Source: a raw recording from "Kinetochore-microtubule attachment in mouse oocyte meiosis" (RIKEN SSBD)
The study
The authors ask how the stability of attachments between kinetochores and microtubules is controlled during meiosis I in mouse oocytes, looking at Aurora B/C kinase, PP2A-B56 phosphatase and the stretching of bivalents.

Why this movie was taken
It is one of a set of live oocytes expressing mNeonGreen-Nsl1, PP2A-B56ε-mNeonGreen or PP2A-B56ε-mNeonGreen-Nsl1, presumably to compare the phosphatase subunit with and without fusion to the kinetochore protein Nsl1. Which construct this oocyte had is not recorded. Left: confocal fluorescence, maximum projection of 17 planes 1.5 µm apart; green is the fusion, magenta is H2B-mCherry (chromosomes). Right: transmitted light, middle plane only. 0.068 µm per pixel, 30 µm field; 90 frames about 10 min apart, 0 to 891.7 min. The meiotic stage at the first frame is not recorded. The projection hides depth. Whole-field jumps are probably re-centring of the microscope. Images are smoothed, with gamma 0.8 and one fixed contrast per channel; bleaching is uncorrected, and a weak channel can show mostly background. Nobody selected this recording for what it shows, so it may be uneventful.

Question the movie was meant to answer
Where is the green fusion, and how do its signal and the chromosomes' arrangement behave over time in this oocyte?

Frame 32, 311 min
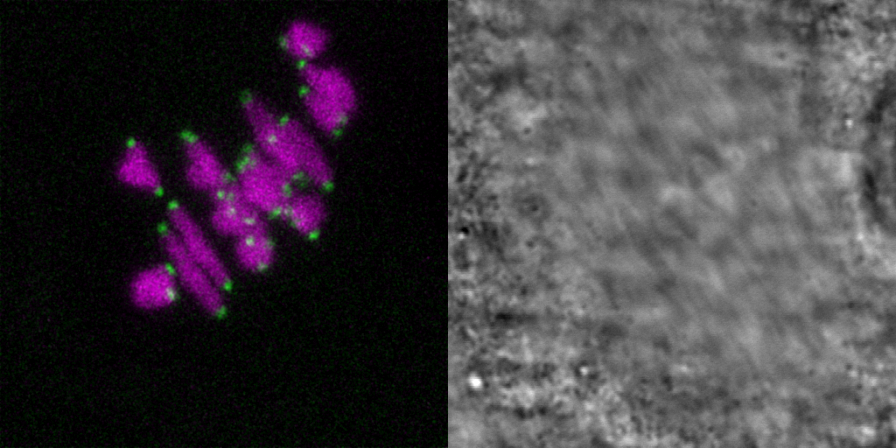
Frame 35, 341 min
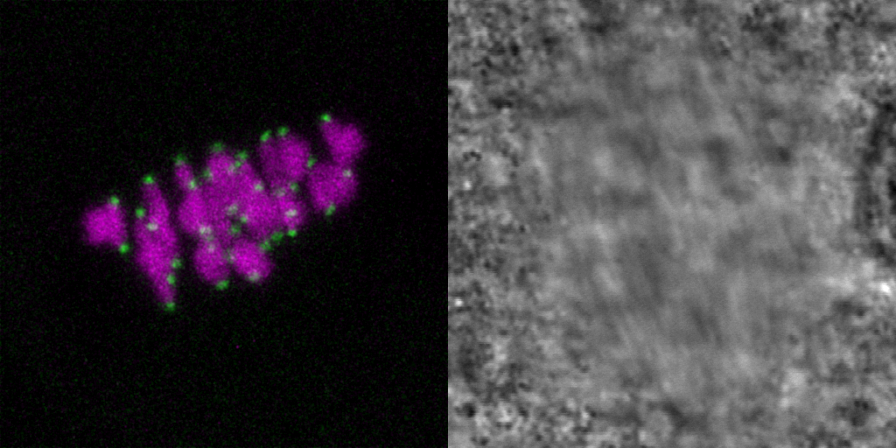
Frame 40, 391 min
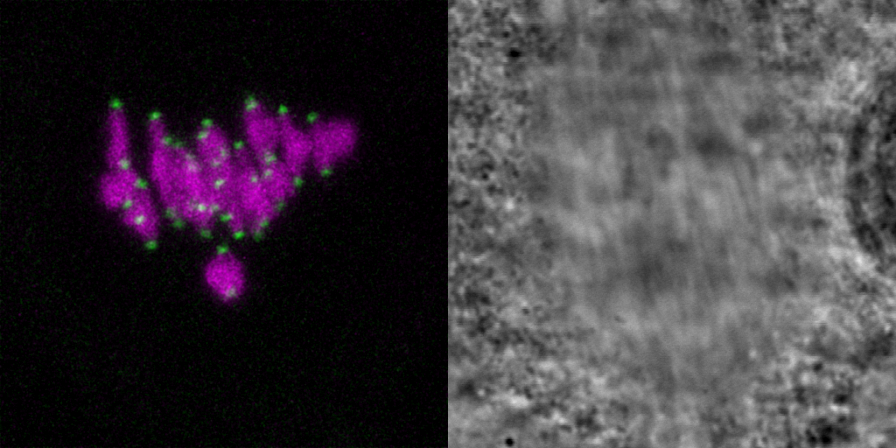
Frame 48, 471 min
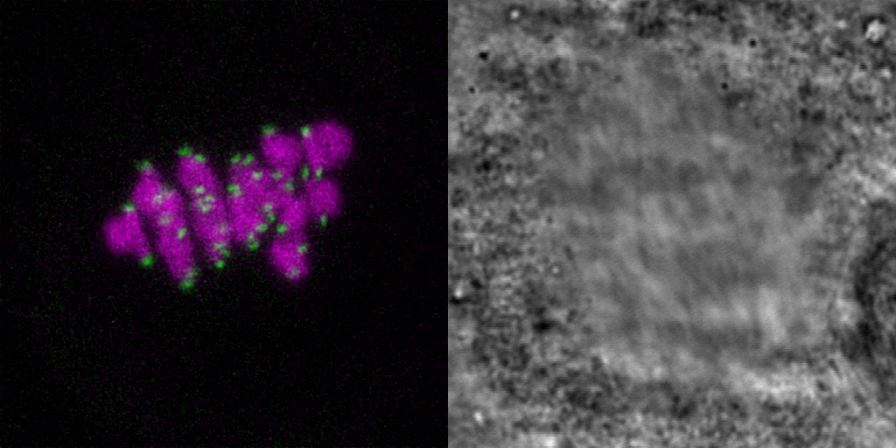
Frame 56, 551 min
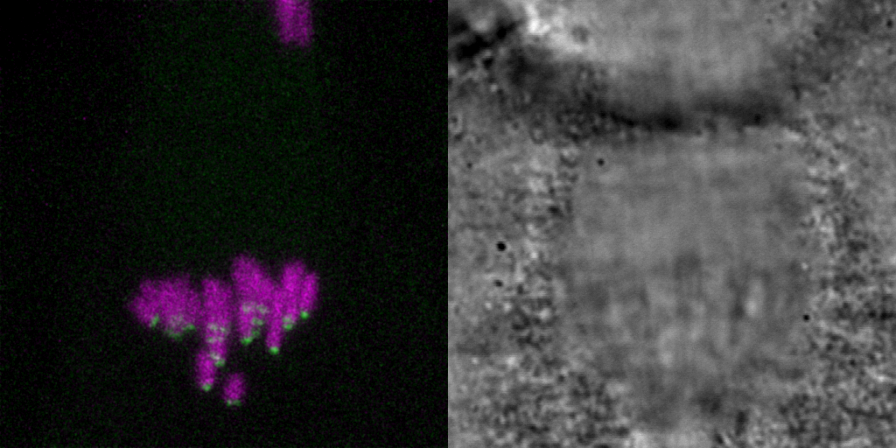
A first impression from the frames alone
The displaced bivalent looks pulled back toward the plate, not dragged to the near pole. Seen: at 381-401 min the plate-facing fusion focus sits at or just beyond the bivalent's edge, sometimes on a short taper, while the poleward focus lies inside the outline of a round, compact body. At 431 min the arrangement is similar. Inference: a kinetochore under force usually protrudes and leads, so the far-pole attachment may be the loaded one, with the near-pole kinetochore weak, side-on or detached. This questions my earlier reading that the near pole captured the whole bivalent. Something else, such as a microtubule push on the arms or spindle flux, may have moved it outward. Its slow return over about two hours fits one working fibre with poor tension. Projection could hide a poleward protrusion in depth.

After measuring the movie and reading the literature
Stray chromosome pair keeps its plate-side kinetochore foremost
One chromosome pair that strays from the meiosis I plate keeps its plate-side attachment point sticking out and its pole-side one tucked in, but it probably had much the same shape while moving away, so the shape does not show which pole is pulling.

The tests the inference needs, z-stack distances and microtubule or Mad2 labelling, could not be run, and the one test of motion that could be run went against it. What follows is about shape, not force.

During meiosis I each bivalent is normally held between the poles by its two kinetochores. In this oocyte one bivalent leaves a formed plate, reaches about 7.7 µm along the spindle axis at frame 39 and later returns. The first reader saw its plate-side kinetochore sticking out and its pole-side one inside the round body. That is correct: the plate-side focus is outside the H2B edge in 10 of 10 frames (38-47) and the pole-side focus inside in 9 of 10. Frames 39-41 are isolated; later ones touch the plate. The foci are about 3 µm apart, against about 5 µm in elongated bivalents of the same movie.

The inference is only partly supported. The pole-side focus already lay inside the body while the bivalent moved out (frames 36-38), and in 23 linked steps the asymmetry was the same outward and inward. A kinetochore that trails on a tether looks like one that leads a pull. Dragging by a protruding, end-on near-pole kinetochore is disfavoured; a side-on grip is not. The return was about 2.5 µm in 30 minutes, then a stall until just before anaphase.

Off-plate axial bivalents in the other three movies tend to look similar. In all four movies 35 of 40 records, or 13 of at most 17 bivalent tracks, have the plate-side end protruding more; one track is reversed and three are about zero or threshold-dependent. But bivalents lying across the radial direction lean the same way, less strongly (48 against 17 of 83), and elongated bivalents off the plate in L5 and L12 are asymmetric too. Part of the pattern may therefore be chromosome folding, with kinetochores turned toward the spindle, or the measure itself. Only seven axial records lie nearer than 5 µm, too few for a control.

The maximum projection could also have produced it: a bent bivalent with its pole-side kinetochore little more than a micrometre away in depth would look the same. Persistence makes this less likely, not excluded.

Unstable, incorrect attachment is what the source abstract describes. Unequal stretch at the two ends of a bivalent is known for cortical versus central poles (PMC6063951); only a possible link to off-plate position is left, and the source full text was unavailable. The observation is real, the force reading is unproven, and its main use is as a caution against reading force direction from shape.

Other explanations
1) Projection of a bent bivalent: the pole-side focus displaced in depth by about 1.2-1.4 µm would appear inside the outline. The maximum projection (planes 1.5 µm apart) could by itself have produced this. Against: persistence over nine frames, equal spot width (weak test), recurrence. About 25%. 2) Anatomy: mouse kinetochores sit at chromosome ends, and unstretched bivalents outside the spindle fold with kinetochores inward, arms outside. For: many prometaphase cases and the general lean of 48 to 17 in non-axial bivalents. Against here: foci 3 µm apart along the axis. About 25%. 3) Near-pole capture dragging the bivalent outward: disfavoured as a protruding end-on pull by frames 36-38; a side-on grip is not excluded. Overlaps with the main reading; about 25% for the exit phase. 4) Polar ejection on arms: acts away from the near pole, so may help return but not exit toward that pole. Low for exit. 5) Edge or spot-assignment bias: low for the isolated frames 39-41; not excluded for the pooled counts. The earlier control (elongated bivalents symmetric) holds only in the main movie, n=10 records, mostly non-axial; elongated off-plate ones in L5 and L12 are asymmetric.

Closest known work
Nearest opened: PMC6063951 (passages): in mouse meiosis I, centromere-to-kinetochore stretch differs between a bivalent's two ends (0.70 vs 0.46 µm), linked to tubulin asymmetry. Same: the two ends differ. Different: cortical vs central pole, direct stretch measure, not displacement from the plate. What is left as new is only the possible link to off-plate position. PMC12457643 (passages): stretching fails in the outer equator in Kif11-haploinsufficient oocytes, merotelic attachment favoured; radial position and mutant. PMC12214816 (passages): chromosomes >5 µm from the equator counted as misaligned in MPS1-inhibited oocytes; no per-end protrusion in passages read. PMC3816256 (passages): congression and stretch live; no per-end comparison in passages read. PMC9364240 (abstract only): longer kinetochore fibres flux faster and centre chromosomes in human mitosis; possible mechanism, untested here.

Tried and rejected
Against the reading: asymmetry does not predict direction (23 pairs); poleward focus already inside during exit; non-axial bivalents lean the same way (48 vs 17 of 83); elongated off-plate bivalents in L5/L12 also asymmetric, so the symmetric-ends control is limited to the main movie; two positives lost or reversed with a per-body edge or near zero (tracks 1 and 7), one reversed (track 15), one threshold-dependent (track 11). Frames 42-43 weak. "Slow return over about two hours" rejected as stated. Frames 48-49 left out of the focus test: ownership unclear. Loss of fusion from the pole-side kinetochore: not supported. Not possible: 3D edge distance, microtubules, Mad2, construct identity.

